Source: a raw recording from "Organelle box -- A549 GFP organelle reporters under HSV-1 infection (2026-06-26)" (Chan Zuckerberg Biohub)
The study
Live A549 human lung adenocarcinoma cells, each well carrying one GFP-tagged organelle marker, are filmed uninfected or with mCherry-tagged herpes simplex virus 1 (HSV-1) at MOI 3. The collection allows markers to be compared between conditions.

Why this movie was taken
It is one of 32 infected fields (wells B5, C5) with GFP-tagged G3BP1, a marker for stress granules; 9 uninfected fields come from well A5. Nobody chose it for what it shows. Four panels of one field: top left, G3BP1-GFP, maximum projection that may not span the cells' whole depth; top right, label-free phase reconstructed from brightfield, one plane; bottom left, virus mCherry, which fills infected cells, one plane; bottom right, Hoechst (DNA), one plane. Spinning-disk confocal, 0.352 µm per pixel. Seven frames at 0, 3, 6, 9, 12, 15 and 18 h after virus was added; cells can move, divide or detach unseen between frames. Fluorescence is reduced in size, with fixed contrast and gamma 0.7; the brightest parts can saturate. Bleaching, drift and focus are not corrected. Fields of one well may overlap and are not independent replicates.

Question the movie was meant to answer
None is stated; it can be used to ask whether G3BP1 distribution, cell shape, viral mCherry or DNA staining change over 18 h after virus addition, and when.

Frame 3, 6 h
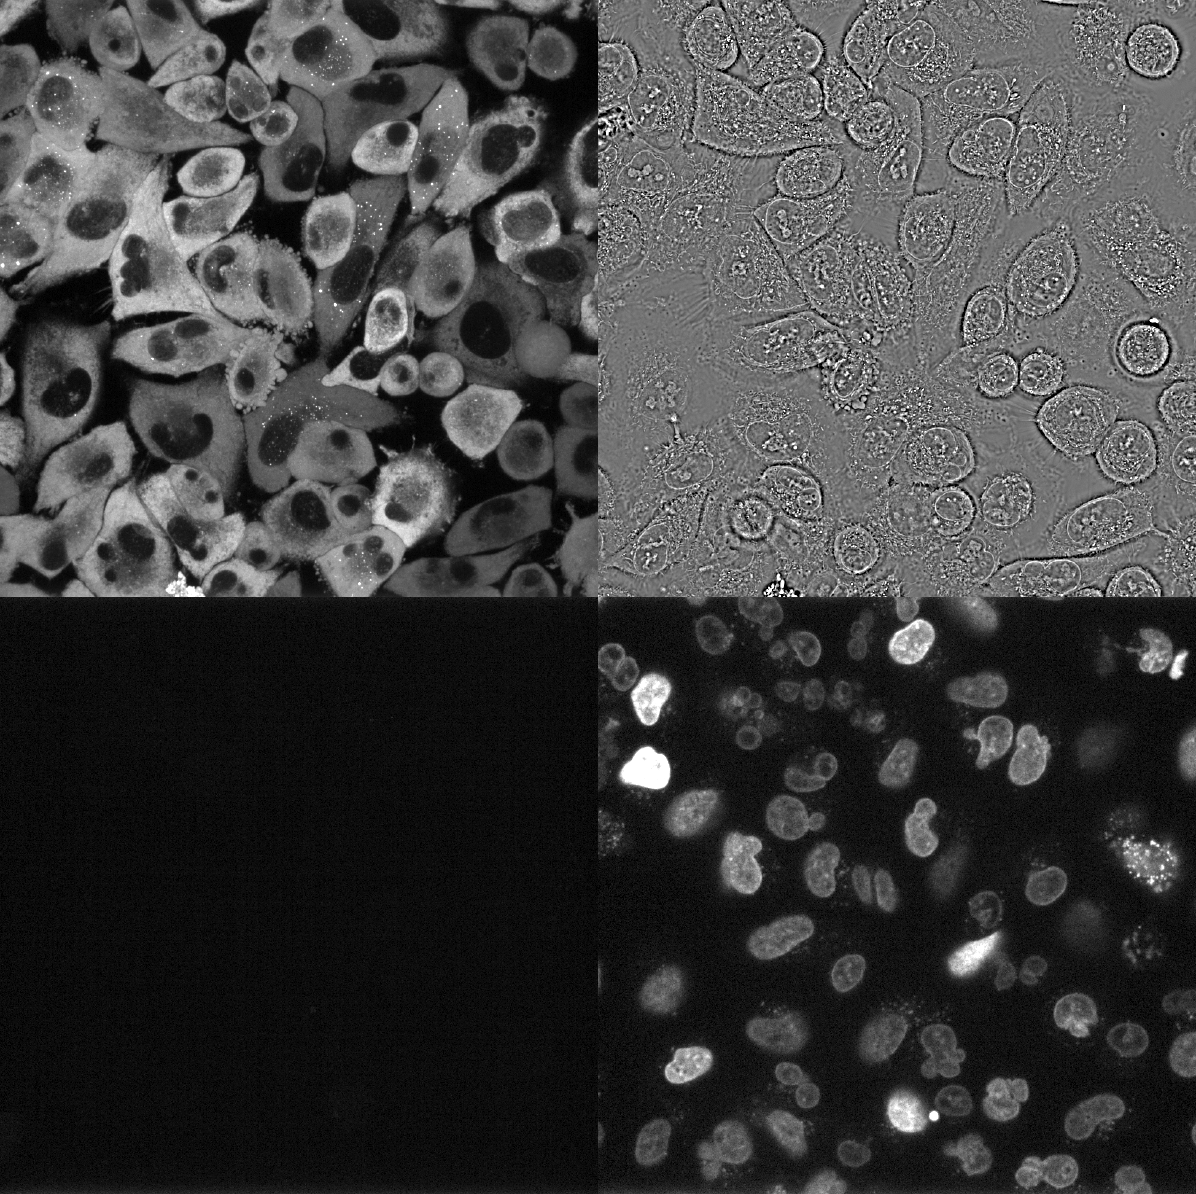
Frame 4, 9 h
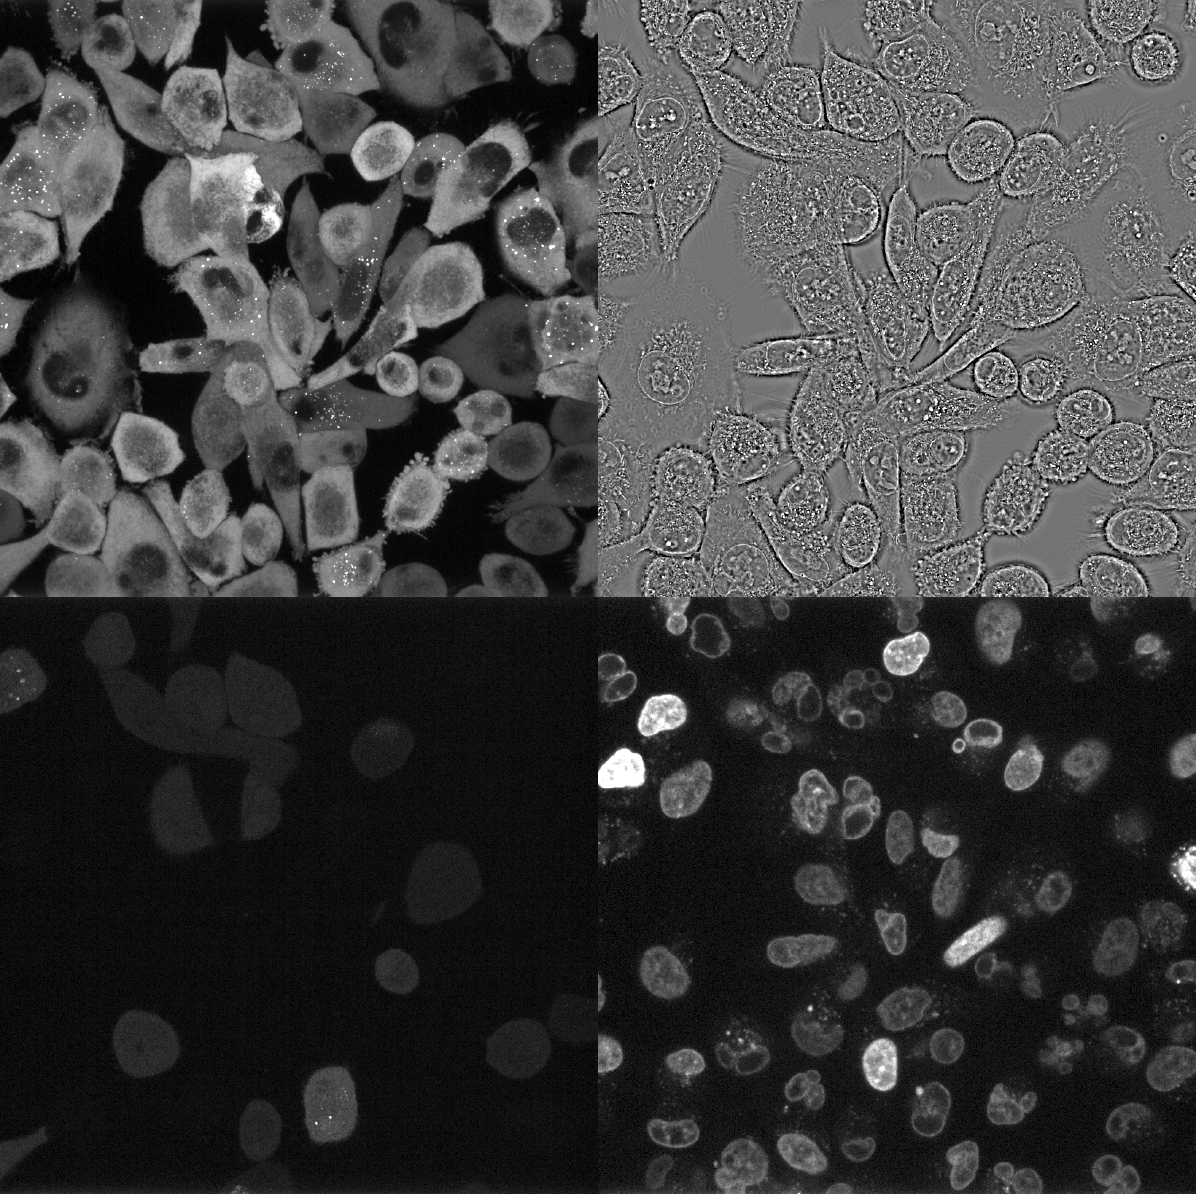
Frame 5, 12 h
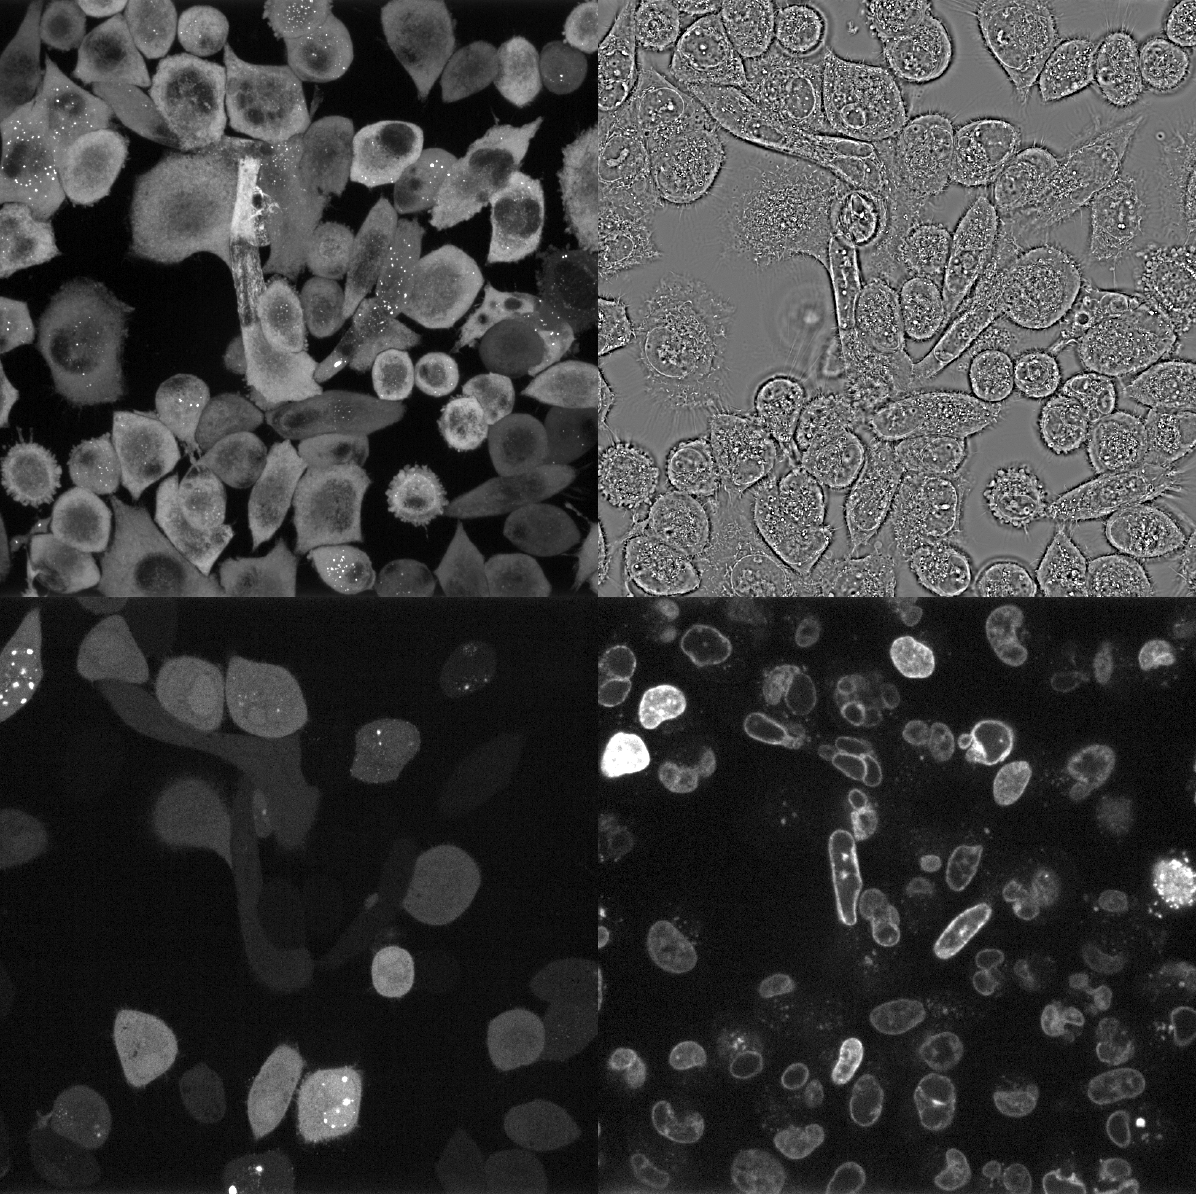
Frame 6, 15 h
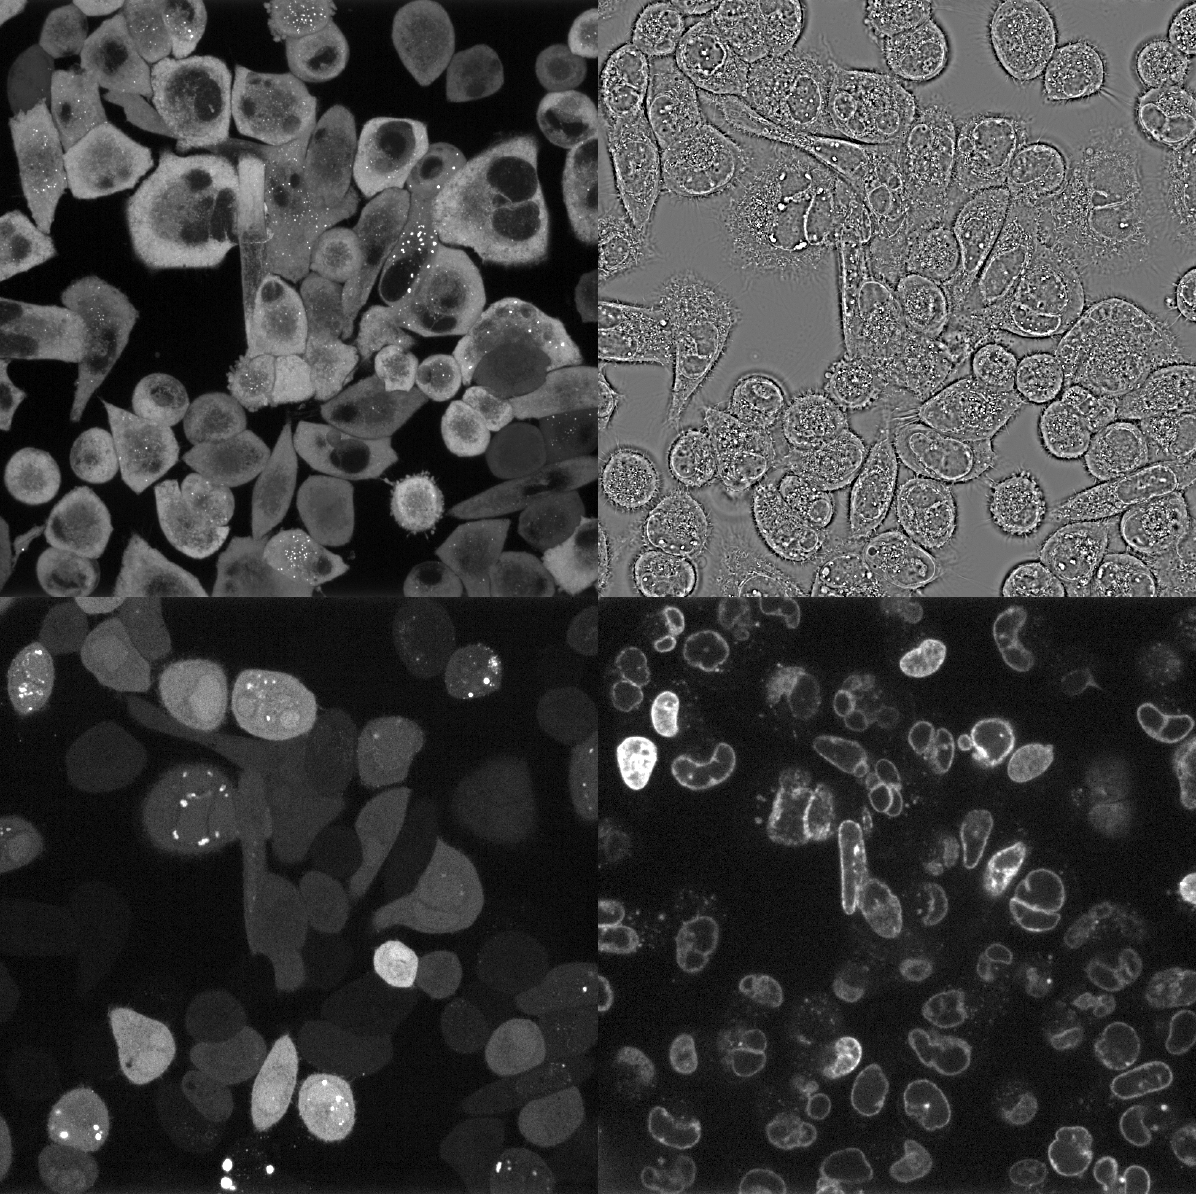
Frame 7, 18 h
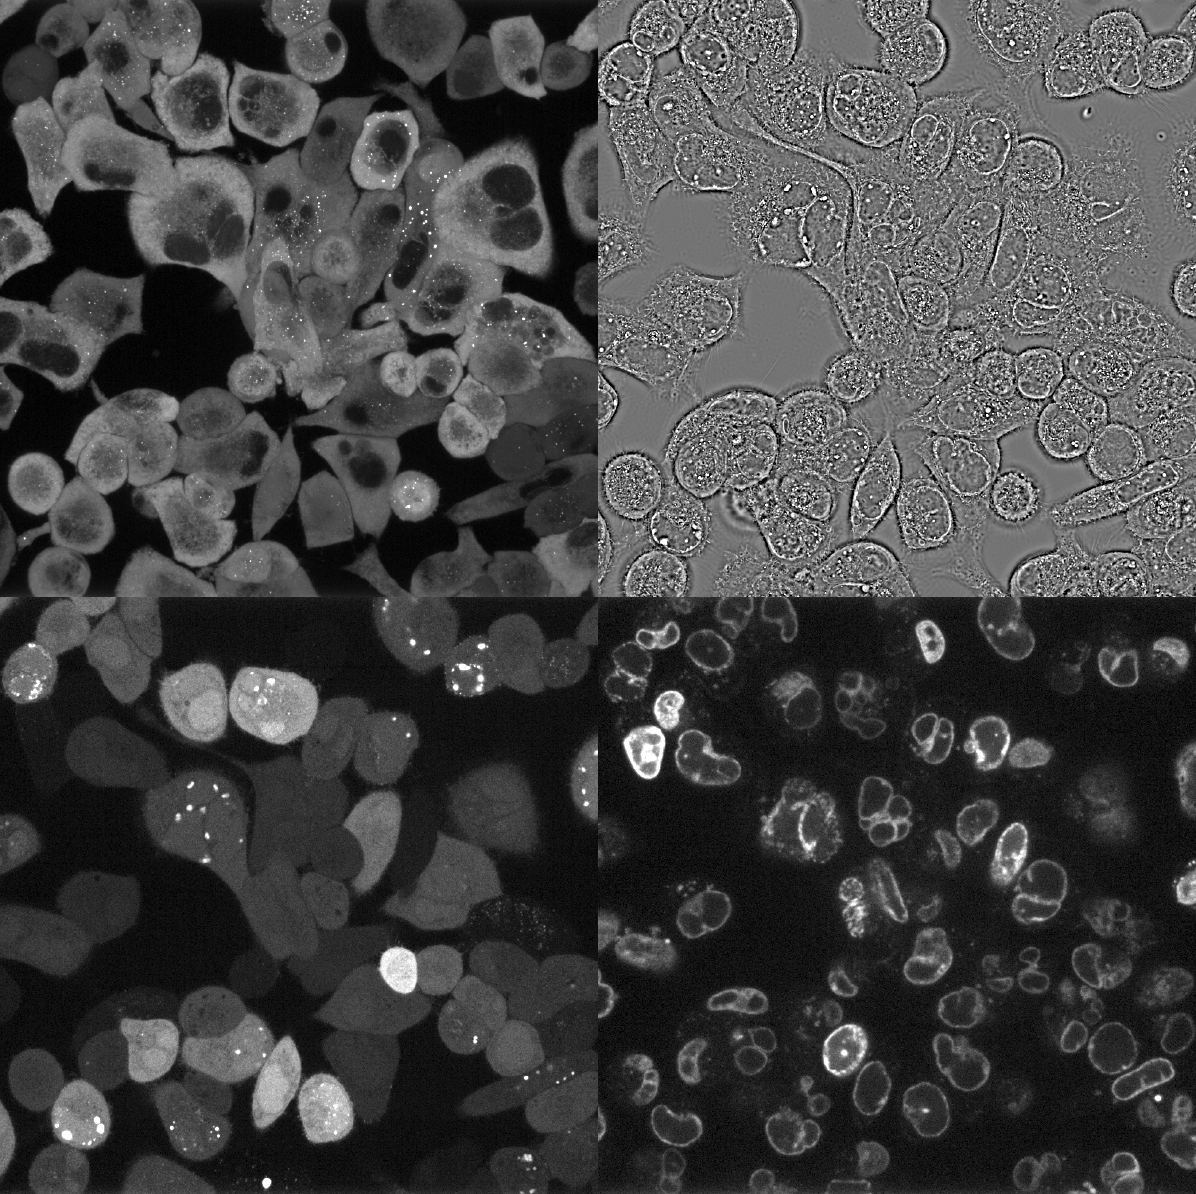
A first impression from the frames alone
G3BP1 granules form and dissolve before viral reporter rises in the same cell. Seen: this cell is diffuse at 3 h, holds about 30 small puncta at 6-9 h and about 7 at 12 h without detectable mCherry. It turns faintly positive at 15 h and clearly positive at 18 h. Known: HSV-1 can oppose PKR and eIF2alpha stress signalling through ICP34.5, Us11 and vhs. Inference: either early viral antagonists clear a pre-reporter stress response, or translation recovers and so lets the reporter accumulate. The order (granules, clearance, reporter) makes the granule phase a possible early checkpoint, not a late consequence of infection.

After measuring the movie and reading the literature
Stress-protein dots sometimes precede herpes reporter signal
In herpes-infected lung cells, small dots of the protein G3BP1 appear; in 4 of 9 hand-picked cells they peak before the virus's red reporter rises, while the other five show reverse order, no reporter, or dots alongside a weak reporter.

What the claim lacks comes first. A checkpoint needs all cells tracked blind, minute-scale frames, an early viral marker and perturbation. None exists here, and the available counts do not support a fixed order.

The first reader's cell is real. It has almost no G3BP1 granules at 3 h, 34 and 31 well-contrasted puncta at 6 and 9 h, 6 at 12 h and 2-4 later; mCherry is at background through 9 h, unresolved at 12 h, clear at 15 h and strong at 18 h. Nucleus and neighbours make one continuous cell likely.

Granule clusters accompany infection: 4 of 4 infected fields, 0 of 2 uninfected, with a strict cut. A looser cut finds a few in uninfected cells, and these are two infected wells against one control well, so replication is weak.

Of nine hand-picked tracked cells, four have granules peaking before the reporter rises. One of those has an ambiguous identity, one has only a faint reporter at 18 h, and one still holds 18 spots when reporter first appears. Two turn red by 9 h and become strongly granular at 15 h, two never turn red (one of these clears its granules anyway), and one keeps granules with a low steady reporter. At field level, reporter-negative area carries about 6- to 30-fold more spots at 9 h in three of four fields; the fourth shows none of this, and slightly the reverse at 6 h. By 15-18 h red areas are granular too.

Could the data form produce this? GFP is a maximum projection and mCherry one plane. Rounding of red cells could hide puncta and inflate the field contrast; I did not test that. It does not readily explain the target, whose diffuse GFP fell. The 3-h excerpting could hide granule cycles and swap cells.

Seen: infection-associated puncta, usually denser early in reporter-negative area. Untested: cause, mechanism, and identity. The small puncta may be RNase L-dependent bodies, which A549 cells make. Late infection or bystander signalling remain open.

The nearest paper I opened shows the same logic for Sindbis virus: transient ZAP granules always precede viral protein, sometimes with no infection following. HSV shutoff at very low ICP4 followed by recovery is known from fixed cells, and HSV-1 induces G3BP1 granules in HT1080 cells at 24-36 h, although a review reports none with wild-type strains. What is left is a modest, unquantified HSV-1 example of a known kind.

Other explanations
Probabilities overlap; these are not exclusive.
1) Bystander or late-infected cells with paracrine granules (about 25%). For: 2 of 9 tracked cells never turn red; such granules known for calicivirus. Against: nothing direct; needs an early viral marker.
2) Independent clocks, or slow cells being a different class (about 30%). For: only 4 of 9 cells show the order, 2 of 9 reverse. Against: negative/positive contrast at 9 h in 3 of 4 fields, which slow cells could also give.
3) RNase L-dependent bodies instead of stress granules (about 45% as to identity). For: small puncta, A549 makes them after poly(I:C). No second marker here. Changes the name, not the order.
4) Detection bias from cell shape (about 15% for the field-level contrast): reporter-positive cells are often rounder, thicker and may hide puncta in a projection. Untested. Against for the target: its diffuse GFP fell, and bright puncta are detected in positive cells at 15-18 h.
5) Lysosomal or autofluorescent dots (about 7%). For: same zone as Hoechst dots, p=0.053 at 6 h. Against: 9 and 12 h null; Hoechst dots at 3 h without GFP dots.
6) Cell mis-identity (about 10% for target; about even for main long left), a check.
7) Focus, bleaching or saturation (<5%): uninfected wells lack strict clusters, but there is one control well only.

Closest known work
PMC6548403 (opened, excerpts), nearest: live ZAP-GFP stress granules in Sindbis infection with mCherry viral reporter; granules can be transient (1-2 h), always precede viral nonstructural protein, sometimes no infection follows. Same: transient granules ahead of a reporter, some cells never positive. Differs: RNA virus, ZAP, tracked populations. Left as new: the order for HSV-1 and G3BP1, in a few cells only, and not a rule here.
PMC13431489 (opened): HSV-1 MOI 1 in HT1080 GFP-G3BP1; granule-positive cells rise at 24-36 h, need replication, and are reduced by PERK inhibition or STING loss. Same virus and marker; differs in cell, time; no per-cell reporter order in the passages read.
PMC6070287 (opened, excerpts): HSV translation shutoff at undetectable or low ICP4, then recovery as ICP4 rises; fixed cells, vhs-dependent. Similar order, different readout.
PMC4810271 (opened): review; granules not seen with HSV-1 F and KOS; late granules with vhs-defective HSV-1. Differs: granules seen here, genotype not stated.
PMC7008361 (opened, excerpts): small RNase L-dependent G3BP1 bodies in A549.
PMC8976915 (opened, excerpts): bystander G3BP1 granules, calicivirus.
PMC6052315 (tried, not available): Burgess & Mohr on stress granules and HSV-1 vhs; could be closer.

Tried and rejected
Needed and not run (tool budget spent): blind tracking of all cells; whether 9 h granules predict 18 h reporter; a cell-thickness control. Cannot be run here: immediate-early marker, second granule marker, viral or host mutants, minute-scale imaging.
Rejected or downgraded: loosest detector (uninfected cells score about 10-26 per 1000 µm2); zero mCherry at 12 h (unresolved); main long left as a clean second case (identity); a universal order (2 of 9 reverse, 2 of 9 never red); overlap test as artefact proof (p=0.053 at 6 h). My first report listed the left-edge cell among negatives; its reporter is faintly up at 18 h (+9), so it is now counted for the order. Windows in a check are circles of unequal size placed by eye.

